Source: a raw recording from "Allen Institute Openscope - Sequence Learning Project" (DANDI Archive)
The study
Head-fixed mice on a running wheel passively watch three 2 s natural movie clips (A, B, C) while a two-photon microscope images four visual cortical areas at two depths each. Random-order sessions come before and after training on the fixed sequence A-B-C. The collection was made to ask whether cortical neurons come to predict a learned sequence, and whether this is common to several areas.

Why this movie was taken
It is one excerpt of many, from a random-order session with no earlier training on record, 60 min in; nobody chose it for what it shows. Awake female mouse 703102 (129 days, Cux2-CreERT2;Camk2a-tTA;Ai93), primary visual cortex, 259 µm deep. GCaMP6f in upper-layer excitatory neurons brightens when a cell fires. Left: fluorescence, fixed contrast. Right: dF/F against each pixel's median in this clip, 0% black to +69% white; flickering speckle is noise. 142 frames over 59.32 s, about 0.42 s apart, each averaging 4 raw frames, so fast events are blurred; smoothed, motion-corrected by the authors, 1.18 µm per pixel. Onsets (s): grey -1.2, 4.8, 6.8, 8.8, 14.8, 26.9, 34.9, 50.9, 58.9; A 0.8, 12.8, 18.8, 22.8, 28.9, 32.9, 44.9, 46.9, 52.9; B 10.8, 30.9, 36.9, 38.9, 40.9, 42.9, 48.9, 54.9, 56.9; C 2.8, 16.8, 20.8, 24.9. Running: 3 s means of 46-75 cm/s until 57 s, then 31.

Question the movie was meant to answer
Which cells change brightness, when, and does this bear any relation to the clips, grey screen or running?

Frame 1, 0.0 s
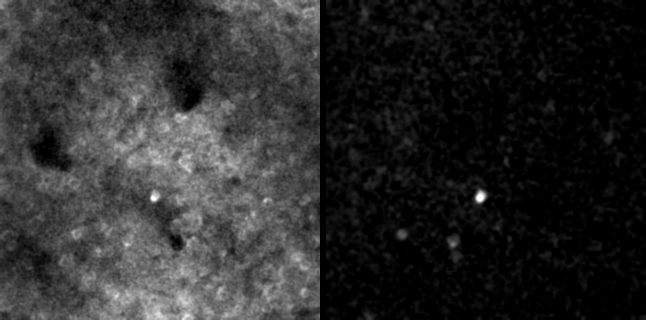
This is a sheet of upper-layer excitatory neurons in primary visual cortex, probably deep layer 2/3, with dark gaps where blood vessels, which carry no GCaMP6f, pass between them. Spikes open voltage-gated calcium channels, and calcium binding brightens the indicator. Many resting somata appear as faint rings because the sensor is largely kept out of the nucleus. These cells combine visual drive relayed through layer 4 with local recurrent, inhibitory and feedback input, and in other mouse work running changes their gain. Their firing is typically sparse. The experiment probes which cells respond to clips A, B and C in random order; with no earlier training on record, this serves as a baseline for learned prediction.

At this moment the mouse is running and has seen grey for 1.2 s, and the population is mostly quiet. One soma-sized cell beside a vessel is strongly active, reaching the top of the dF/F scale, while a cell to its left and a neighbouring pair below it are weakly raised. Grey therefore does not silence every cell. Because GCaMP6f decays over hundreds of milliseconds and we lack the preceding frames, this could be ongoing firing, a response to the grey onset, running-related drive or spontaneous activity; one frame cannot separate them.

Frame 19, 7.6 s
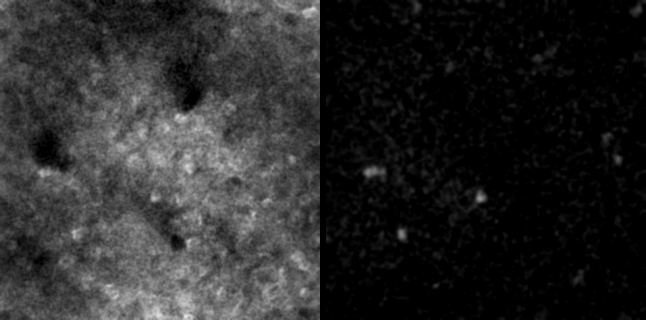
The active set turns over as the stimulus changes, with two neurons returning under grey. The vessel-side cell is already fading before A begins, so the clip did not switch it off. The upper member of a pair beside the left vessel fires from 0.4 s, also before A; about 0.5 s into A its lower partner joins, a cell at the field's edge saturates and fluorescence lifts across the sheet. Late in A almost everything is quiet. One second into C, a cell right of centre dominates, having been only weak in A, and it is fading by 0.2 s into grey. From 0.7 s of grey the vessel-side cell and its left partner, both active under the earlier grey, brighten again. A cell beside the left vessel and a strong one on the right peak near 6.7 s and fade by 7.6 s.

The repeat makes grey-linked firing in the first two more plausible, perhaps through release from movie-driven inhibition or an offset response. The pair below has not returned. Because running stays fast throughout, a simple run/rest switch cannot explain the turnover. With one presentation each of A and C, clip preference is untested.

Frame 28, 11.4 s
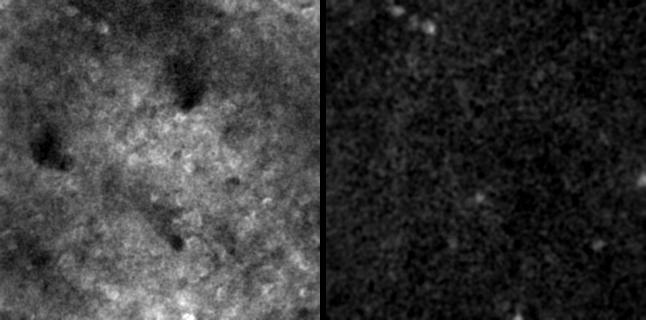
The neurons keep firing in shifting groups under unbroken grey, and a different set appears when B begins. The vessel-side cell, only moderate at 7.6 s, saturates from 8.4 to 9.3 s, then dims to a faint glow by 11.4 s. Its slow, second-scale fall suggests a sustained burst that tapers, slowed further by calcium clearance and sensor decay. Its left partner peaks again near 8.8 s, while single cells right of the upper vessel, at right-centre and just below the vessel-side cell rise and fade at different times.

Because these rises come seconds after grey began, with no new image, a pure offset response explains them poorly; recurrent or internal-state drive is more likely. The vessel-side cell also starts fading before B, so B did not simply switch it off. About 0.6 s into B, new cells light at the upper and lower edges, and one at the right edge that was already faint at 10.9 s. Fluorescence also rises about 6% across the field while the tissue keeps its position, so clip-driven neuropil is likelier than sideways motion, though stray screen light could add to it.

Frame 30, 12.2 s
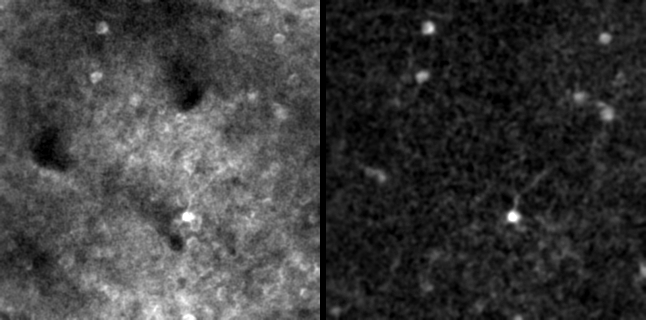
Clip B recruits neurons in succession rather than as one onset volley, as expected if each cell is driven by particular moments of the changing movie, though internally generated firing could also produce this. One second in, a cell left of the upper vessel saturates and another in the lower left flashes; by 1.4 s the first has partly decayed and the second is gone. The upper-edge cell dips and then returns brighter, suggesting two separate bouts of firing.

At 1.4 s a neuron beside the lower vessel, only weakly active one frame earlier, saturates, and three cells appear in the upper right. The lower-vessel neuron also shows a thin process running away from its soma, probably a dendrite filled with calcium by back-propagating spikes during a strong burst. The pair beside the left vessel, which seemed active early in A, glows again, hinting that it is not exclusive to A. Only a second B can show whether this order is clip-locked.

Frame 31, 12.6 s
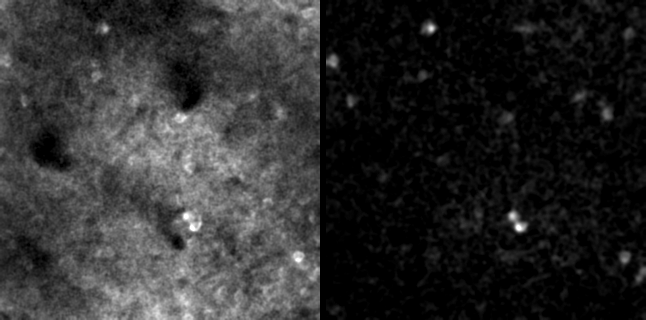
Clip B's final moments recruit another set of neurons while most of the previous one decays. The cell touching the lower-vessel neuron now saturates. It was a dim ring one frame earlier and is now a bright ring around a dark nucleus, so it is a second neuron and not spread from the first. Meanwhile the lower-vessel neuron falls to a partial glow and its process fades almost completely, as expected if its burst ended and calcium was cleared, faster in the thin process with its high surface-to-volume ratio. Firing one after the other, these neighbours probably receive different drive despite their proximity.

Two cells near the left edge, one in the lower right and a weaker one under the upper vessel also brighten. The upper-edge cell stays strong, while the three upper-right cells and the pair by the left vessel dim. The field-wide rise of about 7-8% in mid-B collapses to about 1% in one frame with no tissue shift, consistent with neuropil activity waning as the clip ends. Clip A has not yet begun, so it cannot have caused this turnover.

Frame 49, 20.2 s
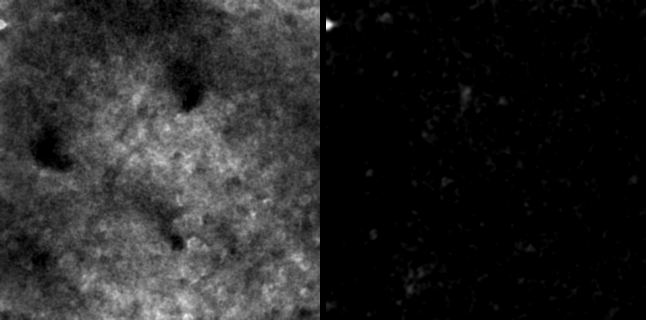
The active group keeps turning over, then shrinks to a nearly silent population with one neuron strongly firing. A begins with a field-wide lift and about ten moderately active cells, but these thin out within a second, the lower-vessel pair decaying with them, and by 1.5 s the sheet is almost silent. Under grey, a central neuron saturates at 15.6-16.0 s, with a thin process that is probably a dendrite, and is already dimming at 1.6 s. The vessel-side cell fires again, moderately, 0.8 s into this grey after staying quiet through A. This supports its grey-linked firing, although its left partner does not return.

By 0.9 s into C the central neuron is quiet and a cell right of the upper vessel dominates until 1.3 s, with a faint streak leading away that may be its dendrite.

At 1.4 s into the third A, only a cell at the left edge saturates. It was not bright at the matching moment of the second A, so A does not recruit it reliably. The general quiet matches late A in both earlier showings, so those moments of the clip probably give weak drive or net inhibition; running stayed fast, so stopping cannot explain it.

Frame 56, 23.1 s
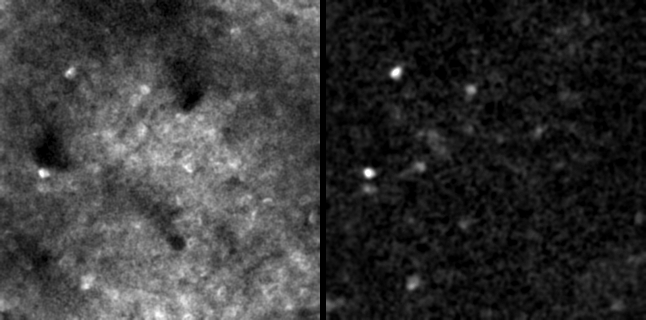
The neurons move from near silence at the end of A to a staggered recruitment through C. The left-edge cell fades by 20.6 s, so late A is quiet again, and almost nothing fires 0.2 s into C. From 0.7 s two touching lower-left neurons brighten together; they saturate by 1.1 s and then decay, as expected after a short burst. A lower-left corner cell also fires mid-C, as it did, faintly in one case, at this phase of both earlier Cs, which makes it the first repeatable C candidate. A cell right of the upper vessel is only weakly active and lies above the one that dominated the previous C, which stays silent, so that response did not repeat.

An upper-left neuron saturates while one left of the lower vessel builds until 22.7 s. The left-vessel pair splits: its upper member is already saturated before A begins, so A did not start it, while the lower one appears only 0.3 s into A.

The lower-left pair also brightens again then, implying new spikes. Fluorescence lifts about 5% across the field, as near the start of each earlier A, with no tissue shift, so clip-driven neuropil is likely, though stray screen light could contribute. Running stays fast, so stopping or starting does not explain these changes.

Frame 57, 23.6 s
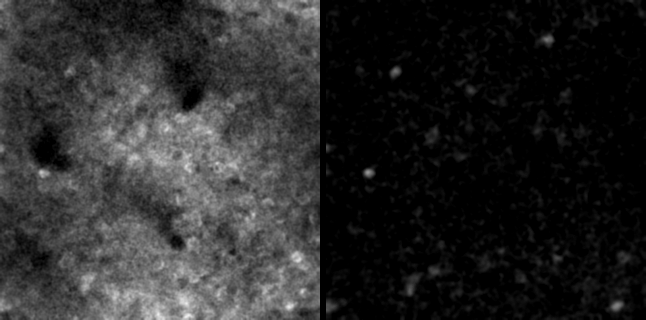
Most neurons active around the C-to-A switch stop firing or slow down by 0.8 s into A, while two others take over. The upper-left neuron and the upper member of the left-vessel pair drop from saturation to a moderate glow in one frame, about what GCaMP6f decay would give after a burst ends. The pair's lower member and a central cell with a faint process, perhaps a dendrite, almost vanish; both were weaker to begin with, and the lower member's response was brief. The lower-left neurons also dim.

Meanwhile one neuron in the upper right and another near the lower-right corner brighten moderately, so the activity shifts rather than simply switching off. The field-wide signal falls from about 5% above its usual level to slightly below it, repeating the early rise and rapid decline of the earlier As, probably because neuropil activity wanes.

The left-vessel pair was also active early in the first A, but its upper cell fired before both of these As and the pair glowed during B, so A-specific tuning remains unsupported.

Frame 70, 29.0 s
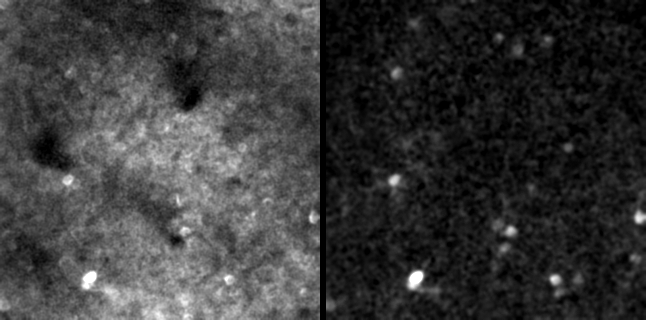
The population falls nearly silent late in A, then recruits cells through C and more widely under grey. Late A has now been quiet in all four showings, consistent with weak drive from those moments; running stays fast, so it does not explain the silence.

The left-vessel pair's upper cell saturates at 24.8 s, as A ends, so C did not start it, and it stays high until 0.8 s into C. By then the two touching lower-left cells and a neighbour of the upper-left neuron are saturated too, and all are fading by 1.2 s. The lower-left pair fired at this same phase in the previous C but in neither of the first two, so C-locking remains only a hint.

At 0.4 s of grey, about ten scattered cells fire together, perhaps as an offset response or late C activity. The vessel-side cell also returns, moderately, peaking at 0.9 s, as under most earlier greys. Most others have dimmed by 1.3 s, when one of the lower-left pair flares again and then saturates. At 29.0 s, cells by the left and lower vessels and at the right edge brighten with a field-wide lift of about 6%. A similar lift accompanied earlier A onsets, so these cells may be part of a fast A response, though some activity carries over from grey.

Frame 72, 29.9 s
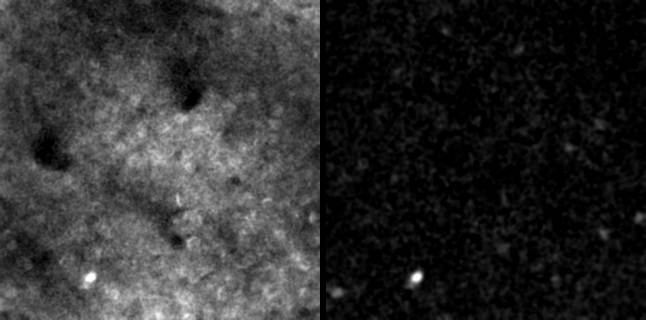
Most of the cells that lit as A began stop firing within its first second, while one neuron keeps going. The left-vessel cell falls sharply by 29.4 s, and the lower-vessel cluster fades more gradually to near baseline at 29.9 s. This fits GCaMP6f decaying after bursts that ended around the switch. The right-edge cell holds at saturation until 29.4 s, so it probably fired into A, then collapses.

Only one cell, right of centre, clearly joins: faint at 29.0 s, it saturates 0.5 s into A and is nearly gone a frame later, as after a short burst. It glowed weakly at this phase of the first A but not in the three between, so any visual response is unreliable.

The brighter lower-left neuron stays strong throughout while its touching partner dims, so they can fire separately. Its activity spans grey and A, suggesting sustained recurrent or internal drive. Elsewhere the sheet is quiet by 1.0 s, earlier than "late A". The field-wide lift also drains away, as in the earlier As, probably with neuropil activity; running remains fast.

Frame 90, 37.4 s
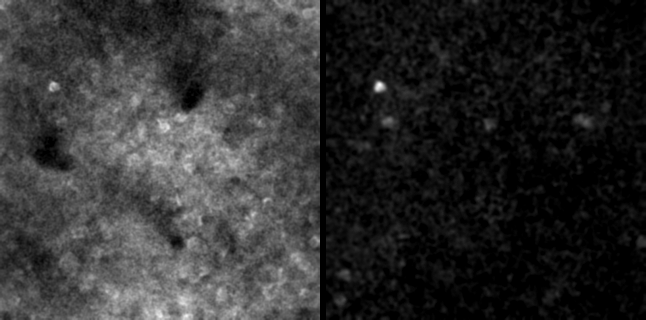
The neurons form a new active group about every second, and many seem tied to no single clip. The persistent lower-left neuron is almost dark 0.2 s into B, so its long bout ended around the end of A. At 1.5 s into B, the right-of-centre cell that flashed early in the preceding A saturates, with others in the lower right. It is faint 0.8 s into the next A, but saturates again 0.9-1.3 s into grey. Firing under A, B and grey argues against A-specific drive and favours broad tuning or recurrent input. A right-edge neuron fires across the end of B.

The lower-vessel neuron, strong at this point in the first B, is not active here, weakening the idea that B replays a fixed order, yet the field-wide lift returns in mid-B at about 4%. As A gives way to grey, an upper-left corner cell and a right-side cell are active and stay so through 1.3 s of grey, so late A is not always silent. Two lower-left cells join then: one is the vessel-side cell's left partner, the other its neighbour, and both fired under grey before. The vessel-side cell itself stays dark. By 0.5 s into B, this group has faded and a different upper-left neuron leads. Running stays fast throughout.

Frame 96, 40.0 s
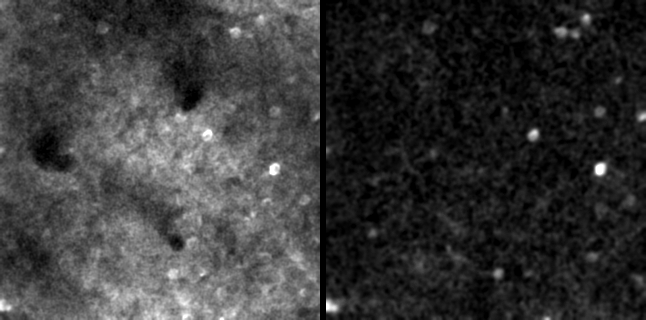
The neurons give the first good sign of repeatable responses to B. An upper-right neuron brightens 1.0-1.4 s into one B and again, with two neighbours, 1.1 s into the next. A fainter upper-left cell and one below the lower vessel also recur at about this phase. The upper-right trio seen in the first B is a different set of cells.

The field-wide signal climbs about 6% between 1.0 and 1.5 s in both clips, as it did in the two earlier Bs, while the tissue keeps its position. This is best explained by neuropil following the clip; in other V1 work neuropil responds more reliably than nearby somata (PMC5519560). Stray screen light could add to it. By contrast, the upper-left neuron that led 0.5 s into one B is silent 0.6 s into the next, and the two strong right-centre cells at 40.0 s were not active at the matching moment before. B drive therefore probably combines with variable recurrent input.

Across the switch, a right-edge cell saturates at 38.7 s and fades as its neighbour, already rising before the second B, peaks at 39.1 s, so the new B did not start either. That neighbour also fired across the end of the previous B, making a late-B or B-offset response possible. Running stays fast.

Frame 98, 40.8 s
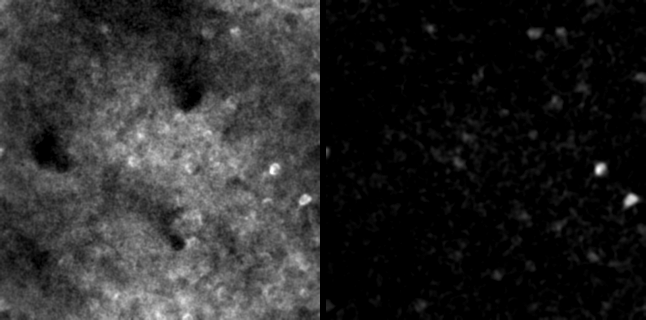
The neurons finish this B by narrowing from a dozen or so active cells to two strong ones. In the upper right, the cells do not act as one unit: by 1.5 s into the clip two of the trio have faded, the third is brighter, and another neighbour has joined it. The cell below the lower vessel peaks at the same moment, and all three of these fall together by 1.9 s, suggesting brief bursts driven by a particular part of B.

The strong right-centre cell stays near saturation and only begins to dim at 1.9 s, so it probably kept spiking, while its companion nearer the upper vessel decays steadily. The right-edge neuron to its lower right, faint until then, brightens sharply at 1.9 s, just before the next B. It was also active at the end of the two previous Bs, so its firing probably follows B's last moments or its offset.

The lower-vessel pair, prominent late in the first B, stays quiet, further evidence against a fixed replay. The field-wide signal sinks late in B as it did then, without a measurable shift of the tissue, so waning neuropil activity is the likelier cause.

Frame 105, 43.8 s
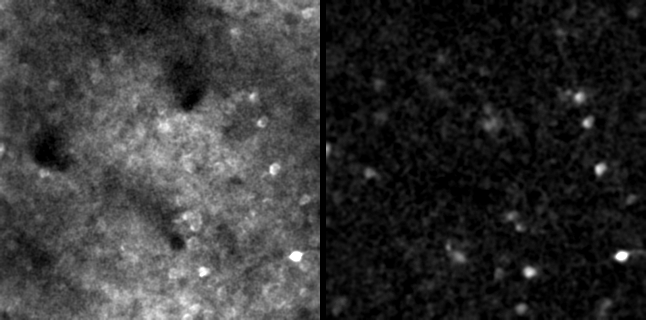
The neurons now give a better case for B-locked firing, this time in bright cells. The right-centre neuron, strong about 1.1 s into the previous B, dims early in this one, saturates again at 1.2 s and stays high to the clip's end. It dips 0.4 s into the next B and is rising by 0.9 s. It was not active at the matching phase two clips earlier, however. Its right-edge neighbour peaks 0.3 s into B and brightens again at the next switch, so it has now fired around the end of four Bs running. Timing that tight favours drive by B's last frames, or its ending, over chance.

The upper-right trio does not return together at 1.2 s, weakening that candidate. A cell below the lower vessel stays active across the switch, suggesting sustained drive. A lower-right neuron, already brightening at 42.9 s, saturates by 43.3 s and shows a thin process, probably a dendrite. By 43.8 s others join, including a weak lower-vessel pair. The field-wide signal again lifts by about 5% in mid-B and sinks at its end, consistent with clip-driven neuropil; the tissue itself does not shift.

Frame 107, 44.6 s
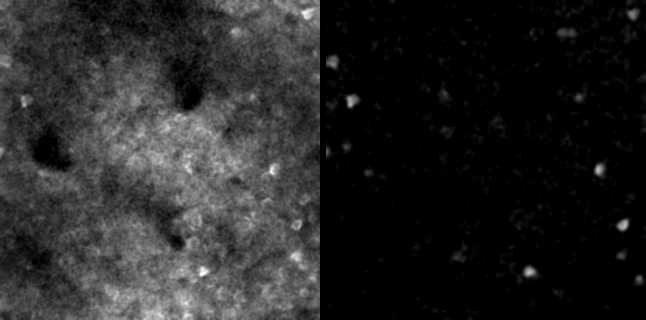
The right-centre neuron strengthens the case for B-locked firing: it saturates 1.3 s into this B, its third consecutive B with strong activity near this phase. It has already dimmed at 1.7 s, whereas last time it stayed high, so response duration varies. Because these Bs ran back to back, a roughly 2 s internal rhythm could mimic clip-locking; a B after a break is the better test.

The cell below the lower vessel also saturates at 1.3 s and then declines, but its activity spanned the earlier switch. In the upper right, the neuron that led the trio flares briefly at 1.3 s beside a weaker neighbour. It has now fired at 1.0-1.5 s in three of four consecutive Bs, so its B response is unreliable rather than absent.

The lower-right neuron decays over two frames and its process is lost first, as after a burst. Others take over at 1.7 s, at the upper left, upper-right corner and lower right. They precede A, so A did not recruit them. The field-wide signal again sinks late in B with no tissue shift, consistent with waning neuropil activity.

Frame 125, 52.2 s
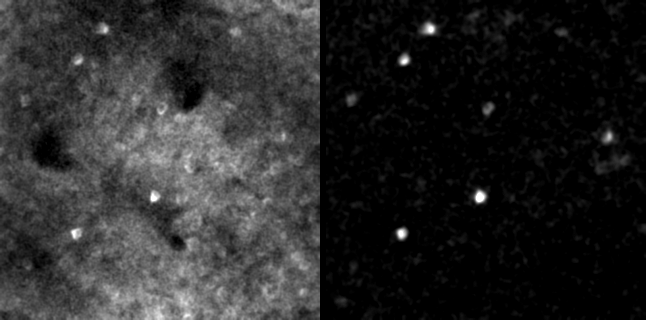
The neurons give the clearest sign yet of a response to A. A cell left of the upper vessel saturates 1.4 s into the first of two back-to-back As, fades to almost nothing by 0.6 s into the second, then saturates again at 1.5 s. Such matched timing suggests drive from that part of the clip, although the same cell was essentially silent in the six earlier As, so it needs another condition, such as a changed internal state. Late A is busy here, so silence is not fixed.

The mid-B upper-right neuron saturates 1.2 s into the next B, its fourth response at that phase, though it also fired during A. The right-centre neuron stays quiet throughout this B, the first after a break, which weakens its B-locking, and the right-edge neuron does not fire at this B's end. A neuron above the left vessel fires in A and B and peaks just before grey. A lower-right neuron starts before B and peaks within it.

Under grey, the vessel-side cell and its left partner saturate together with two upper-left cells. The first was dark at the switch and climbs from 0.4 s, again after grey appears; the partner was already rising. Running stays fast throughout.

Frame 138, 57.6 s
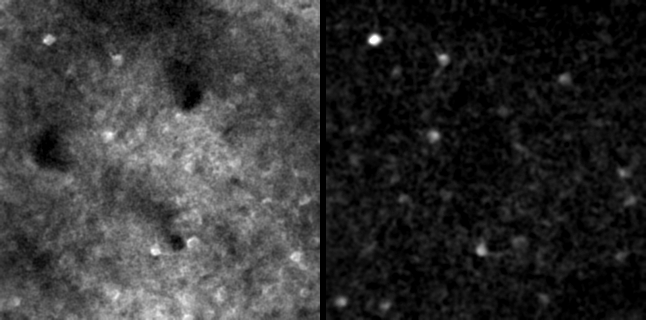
The neurons active under grey mostly stop firing during A, while an upper-right cell fires for a long bout of its own. The vessel-side cell holds near saturation until A begins and then decays within a second, as if the clip ended its drive. The upper-right cell, the one that fired in mid-B before, was already faint under grey, saturates 0.1 s into A, is still saturated at 1.8 s, and fades through the next B. So it is not exclusive to B, and recurrent drive may sustain it. The cell left of the upper vessel fires again 1.4 s into A, more weakly, its third A in a row at that phase and the first of these after a break.

The right-centre neuron is silent through this whole B, having fired late in the preceding grey instead, so its B-locking fails after a break. Another upper-right cell builds through the clip, and three neighbours between the left and upper vessels brighten together at 1.9 s, hinting at shared input. The right-edge neuron fires across the end of B once more.

By 0.7 s into the second B, only the middle neighbour persists, while an upper-left cell saturates and a lower-vessel cell fires. Mean running is lower after 57 s, but this routine turnover does not single out a running effect.

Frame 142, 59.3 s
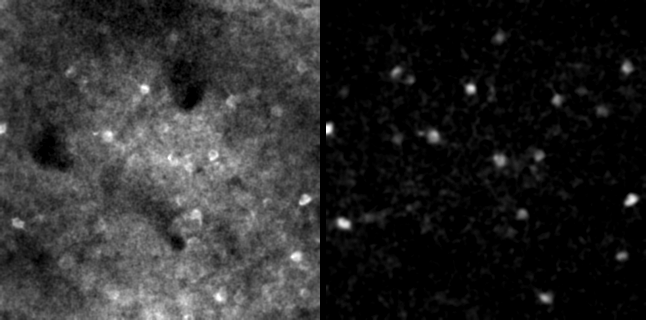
The neurons pass from a thinning B response to a broad burst of recruitment just after grey begins. The upper-left cell fades over two frames and the lower-vessel cell faster, as after bursts. An upper-right cell brightens moderately 1.2 s into B and holds to 1.6 s; it also fired 1.5 s into the previous B, so a weak B response there is plausible. The right-centre neuron stays silent, further weakening its B-locking.

As B ends, a cell above the lower vessel and the right-edge neuron are already bright, so grey did not start them. For the right-edge neuron this is the sixth B of nine with firing around the end, this time with grey following, so it does not depend on which image comes next. By 0.4 s into grey about a dozen cells are active, including new saturated ones at the left edge, lower left and left of the upper vessel. The middle neighbour rebounds, implying new spikes. Scattered cells also fired 0.4 s into an earlier grey, after C, so an offset response is possible, though late-B drive, recurrent activity or slower running could contribute.

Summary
Upper-layer excitatory neurons in V1 combine visual drive with recurrent, inhibitory and running-related input. When they spike, calcium enters and brightens GCaMP6f, which decays over hundreds of milliseconds. Here, firing was sparse and kept changing hands, but the turnover was partly paced by the clips. Across the field, fluorescence rose 2-8% in the middle of all nine Bs, and usually rose as A began and then fell below its usual level. The number of active cells followed: on average about 7 at the start of A falling to 2 at its end, and from 3 to 7 by mid-B, while C began almost silent and filled in. Grey stayed near 4-6. Individual cells were much less reliable. A vessel-side neuron fired under most grey screens and little otherwise (0.0-0.8, 5.5-10.9, 15.6, 27.8, 51.3-53.0 s). The first B recruited cells in succession, ending with two touching lower-vessel neurons at 12.2-12.6 s. A right-edge neuron fired around the end of six Bs. Brief bursts faded within a frame or two, while longer bouts crossed stimulus changes, probably sustained by recurrent or internal drive.

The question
Largely yes for the population, more weakly for single cells. The field-wide signal is clip-locked, as is population activity measured against each cell's surroundings: it exceeded every one of 30 reassignments of the clip order. The same field-wide time course appears at a shallower depth in this mouse and in another animal. Neuropil probably carries most of it, but stray screen light could contribute; the tissue did not shift. The best single-cell candidates are the vessel-side neuron for grey (seven of the eight greys seen for more than half a second, missing only 34.9 s), joined in most by its left partner, and the right-edge neuron for B's end (32.8, 39.1, 41.2, 42.9, 57.2, 59.3 s). A lower-left corner cell fired in all four Cs but also in several Bs. A cell left of the upper vessel fired 1.4 s into the last three As only. The right-centre neuron, strong in three consecutive Bs (40.0-44.2 s), was silent in the other late Bs and fired under grey at 52.6 s, so it is not B-specific. An upper-right neuron fired in mid-B several times but also in A. These cells were picked out afterwards from over 200, so each needs the full session to confirm. Running stayed fast until 57 s, so it cannot simply explain the turnover, but its influence is essentially untested.

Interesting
1. A few neurons prefer the blank screen. The vessel-side cell averaged about 35% dF/F from 0.4 s into grey and about 1% at that phase of clips, often building over a second. Release from movie-driven inhibition could explain this. Fairly confident of the link, not the cause. Longer grey periods and recording or silencing of inhibitory cells would test it.

2. Touching neurons can fire separately: the lower-vessel pair peaked one after the other (12.2-12.6 s), and the lower-left pair fired together in two Cs (21.9, 25.7 s) before one outlasted its partner (28.2-29.9 s). Neighbours may share some inputs and not others. I am confident of the timing, not the cause. Pairwise correlations over the full session, then paired recordings or input mapping, would test it.

3. Some bouts crossed stimulus switches, as in the lower-left neuron (28.2-30.7 s) and the upper-right cell active through A and into B (53.0-55.5 s). Recurrent excitation could sustain them, though repeated visual drive remains possible. Moderately sure they are prolonged firing. Faster imaging with spike inference, and silencing feedback or local cells, would help.

4. Thin processes brightened with strong somata and faded sooner (12.2-12.6, 43.8-44.6 s). They are probably dendrites filled by back-propagating spikes, clearing calcium quickly. Low to moderate confidence, because small focus shifts could mimic this. Fast volumetric imaging with a structural marker would test it.

